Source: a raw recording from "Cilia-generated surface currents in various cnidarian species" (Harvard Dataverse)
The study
Live cnidarians of many groups (corals, anemones, corallimorpharians, zoanthids, octocorals, hydrozoans and various medusa-forming groups) were filmed after a concentrated suspension of fluorescent beads was applied, to trace any water movement along the body surface. There are usually three specimens per species; no treatments or controls are recorded.

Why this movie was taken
It is one recording of that survey, Ricordea sp. specimen #1, a corallimorpharian (generally a flat polyp whose oral disc bears short berry-like tentacles). Beads of 63-75 µm were applied at an unrecorded time. Colour-camera view under red fluorescence lighting: beads are bright dots or clumps, discs when out of focus; tissue tint depends on the lighting. No tissue stain is recorded and cilia are not labelled. Single view, orientation unknown; the round black border is the edge of the optics. About 15 µm/pixel (inferred). 300 frames, 0.1668 s apart, 7.0 to 56.9 s of an 88 s video; one frame in 5 kept, margins cropped. Beads may also move by sinking, leftover flow or the animal's own movement, and may stick in mucus; the whole view can shift with the camera or operator.

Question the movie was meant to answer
Do beads move relative to the animal's surface, and if so where, in which direction and how fast?

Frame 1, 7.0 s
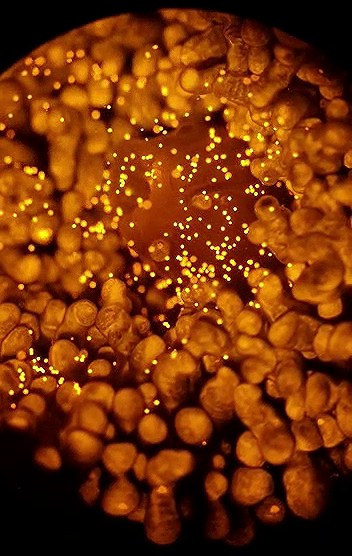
This is a living Ricordea polyp seen over its oral disc, the broad feeding surface crowded with short, berry-like tentacles. Each tentacle is a hollow outgrowth of two cell layers around jelly-like mesoglea, held plump by fluid from the gastric cavity. Here most are rounded and turgid, so the polyp appears expanded rather than contracted. They surround a smoother, nearly bare field of disc with only a couple of small isolated tentacles; this is probably the region around the mouth, though I cannot identify an open mouth.

In other anthozoans, ciliated ectoderm and secreted mucus move particles across the disc, either toward the mouth as food or outward as cleaning, while muscles bend the tentacles and disc more slowly. The beads test whether this surface drives such transport; neither cilia nor mucus is labelled.

At 7.0 s the beads are already down among the tissue. Many lie singly over the bare field, they crowd along one margin where it meets the tentacles, and others sit in clusters between tentacles, while the outer tentacles on that same side carry few. That pattern could reflect transport, mucus trapping, settling into hollows or simply where the suspension was applied. One frame cannot separate these or show direction.

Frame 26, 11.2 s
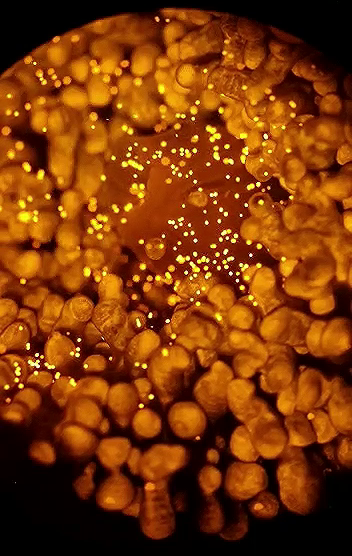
A current is running over the polyp's mouth-side disc and out across its far tentacles. On the sunken tissue beyond a pale fold, a score of beads stream together around the fold's tip and on to the far margin at about 0.1-0.16 mm/s; others are already moving outward over the far tentacles at 0.1-0.2 mm/s, while those tentacles shift less than 0.1 mm. Nearer the isolated disc tentacles movement is slow.

At the fold itself, some beads are cut off by its edge and glow through it, so the fold overhangs a gap and beads are slipping beneath it. That makes it a good candidate for a lip of the mouth, though no open mouth is seen.

Among the outer tentacles of the bead-poor side, one bead moves inward by about 0.45 mm relative to the tissue between 7.7 and 9.8 s (0.2 mm/s). A bead pair beside one tentacle rides with the tissue, probably held by mucus or contact, while a nearby pair swivels by about 60° with little net travel, suggesting local shear. Ciliated ectoderm probably drives some of this; residual flow remains possible, and sinking alone would not turn a pair or hold beads to shared streams.

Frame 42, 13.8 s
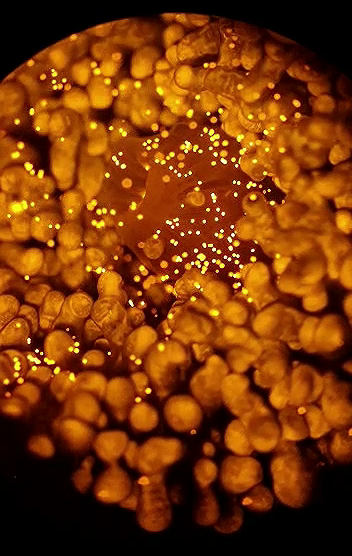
Beads are now tucking under the fold, showing that water has a way in beneath this flap of the disc. At the fold's base one bead is steadily covered by the edge while its light still shows through the tissue, and at about 13.3-13.8 s another begins to slide under the tip. Tissue at the edge barely moves, so the beads are being carried. In other anthozoans cilia bring particles to the mouth [PMC13319206], and this gap could be the mouth or only an overhang leading to it.

The stream around the tip continues toward the far margin at about 0.1-0.17 mm/s, so beads thin out beyond the fold and regroup past its tip. Between the opposite margin and the first tentacles, an elongated bead or bead pair advances toward the disc by about 0.25 mm relative to the tissue (0.1 mm/s), turning as it goes.

Farther out, the pair beside a tentacle is still held fast, while its neighbouring pair swivels another 20° or so. The tentacles' slight convergence is not muscular contraction, because the optical border shrinks inward with them.

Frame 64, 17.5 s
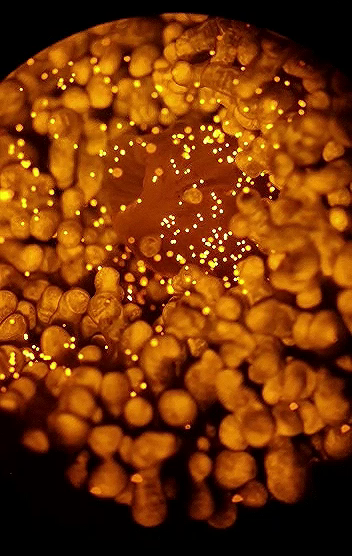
Water runs along the fold and through the gap beneath it in both directions. The bead tucked under the fold's base disappears completely by about 15 s, but at 14.5 s a bead comes out from beneath the side of the fold and moves outward over the sunken tissue at up to 0.5 mm/s. On top of the fold, beads from its base run along it toward the tip, speeding up to about 0.3-0.4 mm/s. This is several times faster than the surrounding water, which favours a locally driven current, probably ciliary, over leftover flow, without proving it.

Higher up, two large out-of-focus beads creep outward at only about 0.06 mm/s, and the stream around the tip still carries beads to the far margin at about 0.12-0.14 mm/s. Over the tentacles beside the sunken tissue, some beads drift inward at roughly 0.1 mm/s.

Both outer bead pairs ride with the tentacles, so shear there is weak. The bead-poor side's tentacles shift about 0.12 mm, mostly toward the disc, while most far tentacles and the optical border stay nearly still; slow flexing of the polyp or a change of view could do this.

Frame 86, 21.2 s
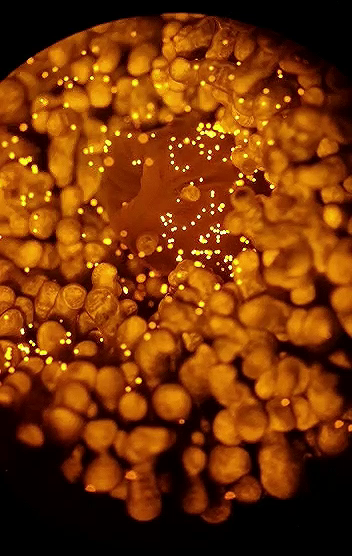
The fold is the fastest transport route on the disc. A pair of beads and then single beads run along its edge from base to tip at about 0.4 mm/s between 17.5 and 19.3 s, then join the slower stream to the far margin (0.1-0.13 mm/s). At 19.5 s a bead crossing the sunken tissue reaches the fold's side and slips out of sight beneath it, and another at the base is gradually covered. Such focused flow along and under a flap fits ciliary currents at a mouth lip, which in black corals run to the mouth and then spread sideways toward the tentacles [PMC13319206]; I cannot see what lies beneath.

Three large out-of-focus beads above this move outward in parallel at only about 0.05-0.06 mm/s, so water higher up is slower. Over the far tentacles beads still travel outward at about 0.13 mm/s.

The bead-poor side's tentacles shift about 0.12 mm, mostly toward the disc, keeping their spacing; bending of the disc or a change of tilt could do this. One outer bead pair swivels again by about 20°, while the nearby pair holds its angle, so attachment differs over very short distances.

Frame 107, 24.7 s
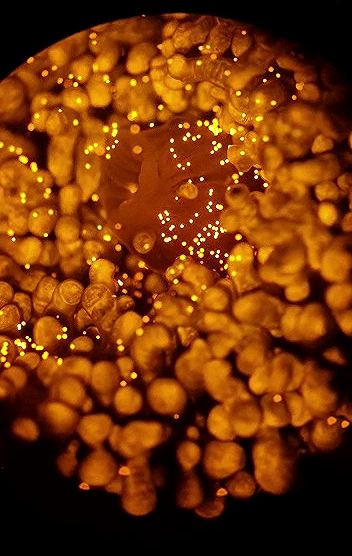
The polyp's fold keeps taking in beads from the sunken tissue. One bead crosses that tissue at about 0.4 mm/s and vanishes under the side of the fold by 23.0 s; a second races to the fold's base at about 24 s and lies beneath it by 24.7 s, its light spreading through the overlying tissue. The tissue there shifts by only a few hundredths of a millimetre, so the beads are moving, not the fold closing over them. Entry under a lip would suit feeding, but a recirculating eddy beneath an overhang would also draw beads in.

Above, two out-of-focus beads keep gliding outward at about 0.05-0.07 mm/s, and beads follow the far margin at 0.12 mm/s and leave over the far tentacles at about 0.1 mm/s. Slow water above and fast movement at the fold persist together, which favours a local driver.

The bead-poor side's tentacles shift about 0.13 mm without shortening, while the far ones move less, still consistent with muscular bending or changing tilt. One outer bead pair turns a little more while its neighbour stays fixed, so uneven tethering, probably in mucus, persists.

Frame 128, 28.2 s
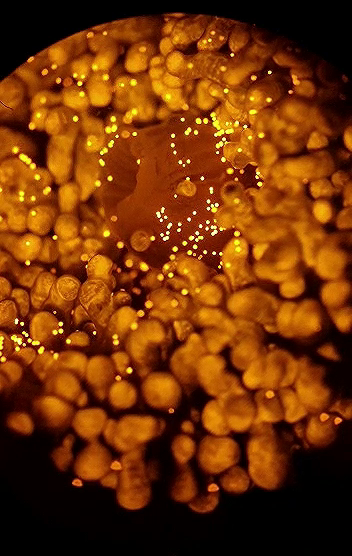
Water that enters beneath the fold also comes back out. The bead at the fold's base disappears by about 26 s, but beads emerge from under the side of the fold at about 25.0 and 26.3 s and move outward across the sunken tissue at 0.2-0.3 mm/s. They slow near the tentacles, where more beads now line the tentacle feet than at 24.7 s. At 28.2 s another bead is half hidden as it passes under the fold's tip. I cannot tell whether the emerging beads are those that went in, but in-and-out traffic means that entry alone is not swallowing. In black corals particles are occasionally ejected from the mouth as well as carried to it [PMC13319206].

Along the far margin beads travel at about 0.1 mm/s. On the opposite half, the crowded beads stay largely in place, so transport is not disc-wide.

The bead-poor side's tentacles shift another 0.12 mm, the isolated disc tentacles less than half as much. That gradient keeps slow bending or changing tilt plausible; no tentacle visibly shortens. Both bead pairs there ride with the tissue.

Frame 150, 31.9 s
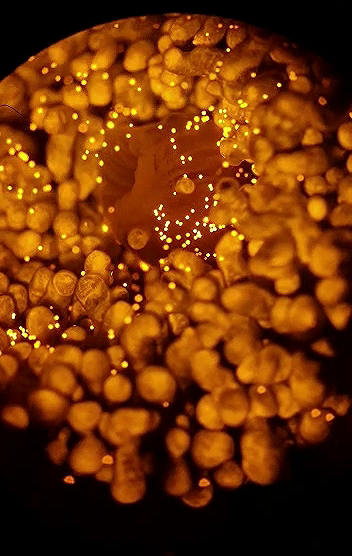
A small circulation cell is working at the side of the fold. The bead at the tip slips beneath it at 28.2 s, a glint shows at the edge, and at 28.7 s a bead comes out along the side and shoots outward, averaging about 0.3 mm/s before slowing at the tentacles. Near 31-32 s a bead that had lain by the tentacles swings back toward the fold. In at the tip, out at the side and back again describes an eddy dipping under the lip, whether or not some beads are swallowed. Ciliary eddies of 0.2-0.5 mm are known over other corals [PMC7200650], but no cilia are visible here.

A slower stream still carries beads along the far margin at about 0.1 mm/s, past the edge and over the tentacles. The sunken tissue itself is now almost bare of beads. The crowded group on the opposite half keeps much of its arrangement, suggesting slow water there or beads held by mucus.

The bead-poor side's tentacles shift about 0.12 mm without shortening, and the opposite ones less, so slow bending or tilt continues. The bead pairs there still ride with the tissue.

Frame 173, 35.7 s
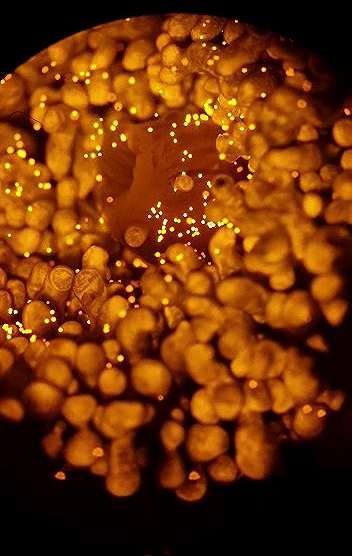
The polyp's far margin is collecting beads while others gather at the fold's tip. Beads follow the margin beyond the tip at about 0.1 mm/s, and several now form a row along the foot of the tentacles there, so some probably pause or catch while others pass over. By the end two beads have drawn together beside the fold's tip, and the tissue next to them glows, as it does when a bead lies underneath; another has therefore probably just gone under the lip.

Flow is much slower near the isolated tentacles: the short chain beside the more central one creeps toward the far margin only about 0.06 mm farther than that tentacle (0.015 mm/s). This fits slow water or mucus close to the tissue, with the faster current confined to the fold and the outer stream.

The bead-poor side's tentacles shift another 0.12 mm without shortening, keeping slow bending or tilt plausible, and their bead pair rides along unchanged. Some outermost beads move slightly farther sideways, which could be weak flow at the polyp's edge or parallax if they lie higher than the tissue.

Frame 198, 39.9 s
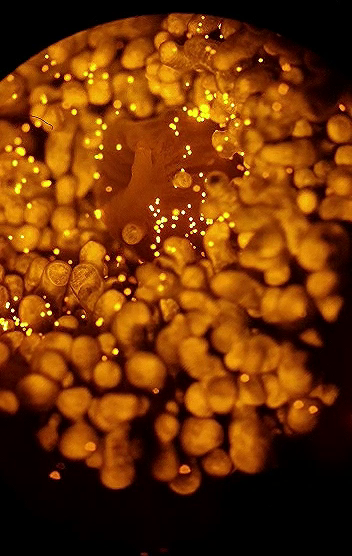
The fold's tip is taking in beads. Between 36 and 38 s a bead's glow spreads through the tip, the pair waiting beside it separates, and one of them sweeps in at about 0.4 mm/s, is cut off by the edge and disappears; the other backs away and stays outside. Their light passing under thin tissue explains most of the tip's changing look. Afterwards a fine line across the tip stands out, perhaps two lips meeting, so a small muscular movement is possible but not shown. Entry is now clear, swallowing is not, because beads have also come out of this gap.

A bead leaves the crowded group and travels along the fold at about 0.2 mm/s, following the route used earlier. Along the far margin, the loose row draws into a tight clump at the foot of the tentacles, which move little; beads probably catch there, perhaps in mucus.

The short chain near the central isolated tentacle creeps on at only about 0.015 mm/s relative to the tissue. The bead-poor side's tentacles shift about 0.13 mm without shortening, and their held bead pair rides along nearly unchanged.

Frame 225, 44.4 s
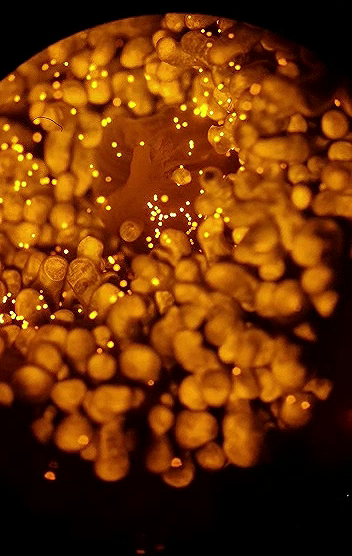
Exchange through the gap under the fold continues in both directions. At 40.4 s a bead emerges at the side of the fold and moves outward, at first about 0.4 mm/s, slowing beside the tentacles; at about 40.7 s a bead goes under the tip, and another does so near 44 s. Beads along the tentacle feet beside the sunken tissue loosen and spread back toward the fold. One of them crosses above the tip, covering about 0.4 mm at 0.09 mm/s over nearly still tissue. Inward and outward paths lying side by side fit an eddy at the lip, which would repeatedly bring particles within reach of a mouth.

Above the crowded group, an out-of-focus bead drifts toward the disc centre at roughly 0.05 mm/s relative to the tissue. The crowded beads draw into short, linked chains, probably held together by mucus close to the surface. The far-margin clump loosens somewhat, with more beads over the tentacles beyond it, so trapping there is at least partly temporary.

The bead-poor side's tentacles shift about 0.15 mm without shortening, carrying their bead pair unchanged.

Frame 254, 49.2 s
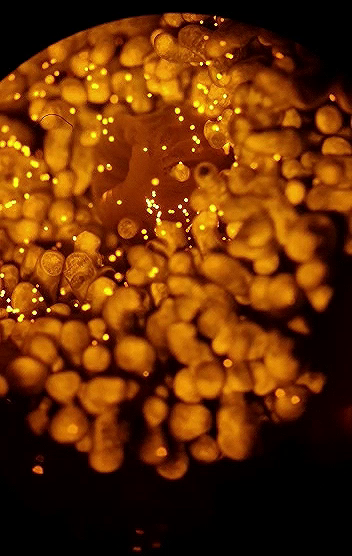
Beads keep passing over the fold's tip onto the main disc, so the inward current there is sustained. The bead that had reached the tip travels on by about 0.3 mm (0.07 mm/s), and a second follows the same way from the sunken tissue at about 0.07-0.08 mm/s; both now lie beyond the tip. At about 45 s a bead also appears from beneath the side of the fold, so water still comes out of the gap. These paths are slower than the rush of beads seen along the fold, which suggests these beads ride farther from the surface or that the current has weakened. No bead is seen going under the fold in this interval.

The out-of-focus bead above the crowded group continues toward the disc centre at about 0.05 mm/s relative to the tissue. The linked chains partly break apart, leaving denser groups on either side, so any mucus binding them is probably loose or yields to shear.

The bead-poor side's tentacles shift about 0.15 mm without shortening, and their bead pair keeps its angle. Several out-of-focus beads over the outermost tentacles slip slightly farther sideways; weak edge flow and parallax remain unresolved.

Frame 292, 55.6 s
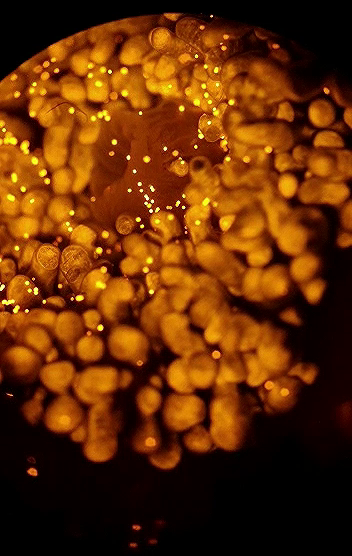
The current under and along the polyp's fold picks up beads again. One bead dives to the fold's base at about 49.5 s and fades beneath it over the next 2 s; others slip under the side at 51.4 s and under the tip at 53.4 s. At 54.0 s a bead comes out at the side and loops outward, so the gap still works both ways. The entering beads move at about 0.3-0.6 mm/s just before they vanish.

The crowded group stays compact until about 52 s, then strings out along the fold toward its tip. Its leading bead advances about 0.6-0.7 mm by 55.6 s, averaging 0.2 mm/s with a burst near 0.35 mm/s, while the nearest isolated tentacle moves less than 0.1 mm. Mucus that had held the beads probably yielded, or the current strengthened locally. In the same seconds a bead passes outward over the tip toward the far margin at about 0.16 mm/s, so not everything reaching the tip is drawn under.

The bead-poor side's tentacles shift about 0.2 mm without shortening, carrying their bead pair. Particles beyond the polyp drift roughly the same way, though less, so a view or tilt change could contribute as well as muscular bending.

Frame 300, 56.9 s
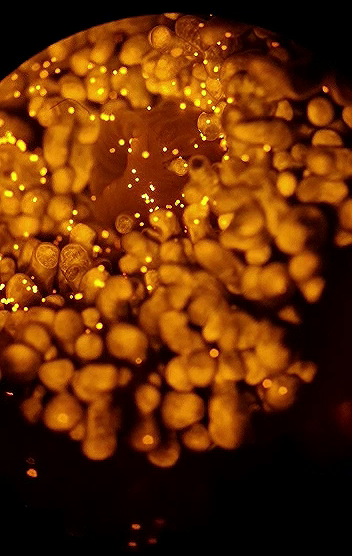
The fold's current delivers the leading bead of the chain to the fold's tip. It gains about 0.26 mm in 1 s, and from 56.5 s it is half hidden by the edge, with the tissue beside it glowing, so it is starting to pass beneath the lip. The next two beads follow at about 0.24 and 0.16 mm/s, so the surge has not eased; it weakens only toward the rear of the chain, where beads may lie in slower water or mucus. Beside the fold, the bead that had looped outward turns back and approaches again at about 0.16 mm/s, completing another circuit of the eddy.

This looks like particle delivery to a mouth lip, but with beads also leaving the same gap I would not call it ingestion.

The bead-poor side's tentacles shift by only about 0.04 mm without shortening, and their held beads ride along, so nothing new separates slow bending from tilt. Overall, beads move relative to the tissue fastest at the fold, more slowly elsewhere, and the recording cannot show directly whether cilia drive them.

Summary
The Ricordea polyp holds its plump tentacles around a bare oral disc, where a pale fold overhangs a sunken area and is probably a lip of the mouth. Throughout the movie beads slip beneath this fold, glowing through the thin tissue before they vanish (for example at 12-15, 19.5, 23, 24-26, 36-38, 49.5-51.5 and 53.4 s), and others come out from under its side (14.5, 25.0, 26.3, 28.7, 40.4, 45 and 54.0 s). Beads run along the fold toward its tip, most clearly at 17-19 s and again after 52 s, when the crowded group strings out and its leader starts to pass under the tip. A slower stream carries beads around the tip to the far margin, where they clump near 40 s and partly loosen, and outward over the far tentacles. Roughly 120 beads lie over the disc at 7.0 s and about 30 at 56.9 s.

The bead-poor side's tentacles shift about 1.6 mm, mostly toward the disc, keeping their spacing, while opposite tentacles move from about 0.1 to 0.7 mm. The bare disc shrinks by some 40%. Muscular bending or folding could do this, but view or tilt change remains possible, since particles beyond the polyp also drift. Beads enter the gap under the fold, but swallowing is not shown.

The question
Largely answered for movement, not for its driver. Beads move relative to the surface along three main routes: along and under the fold at about 0.2-0.6 mm/s; back out from under its side at 0.2-0.5 mm/s; and around its tip to the far margin and outward over the far tentacles at about 0.1-0.17 mm/s, with slower paths near 0.05-0.09 mm/s. Some beads move inward among tentacles at about 0.1-0.2 mm/s. Crowded beads near the opposite margin mostly stay put, and some ride fixed to tentacles. The fastest flow stays at the fold for 50 s, which favours a local, probably ciliary, driver over leftover flow. Black corals also carry particles to the mouth by cilia and occasionally eject them [PMC13319206]. Without a dead or cilia-arrested control, and with bead heights unknown, this is an inference.

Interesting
1. Beads pass under the fold and others reappear at its side, sometimes within a second. This may be an eddy dipping under a mouth lip, or intake and outflow at the mouth itself. The passage under the fold is certain, its identity as the mouth likely, ingestion open. Filming from the side, then checking the gastric cavity for beads, would decide.

2. The disc loses most of its beads within 50 s, and their density falls by more than half, so shrinkage of the disc is not the whole cause. Outward streams and entry under the fold both remove them; encroaching tentacles cover some. The loss is fairly certain, the shares are not. Tracking every bead in living and cilia-arrested polyps would separate these.

3. Some bead pairs stay fixed to tentacles while close neighbours swivel, and crowded beads form chains that later break apart. Patchy, yielding mucus could explain this, with low-to-moderate confidence. Lectin staining of mucus during bead tracking, and gentle mucus removal, would test it.

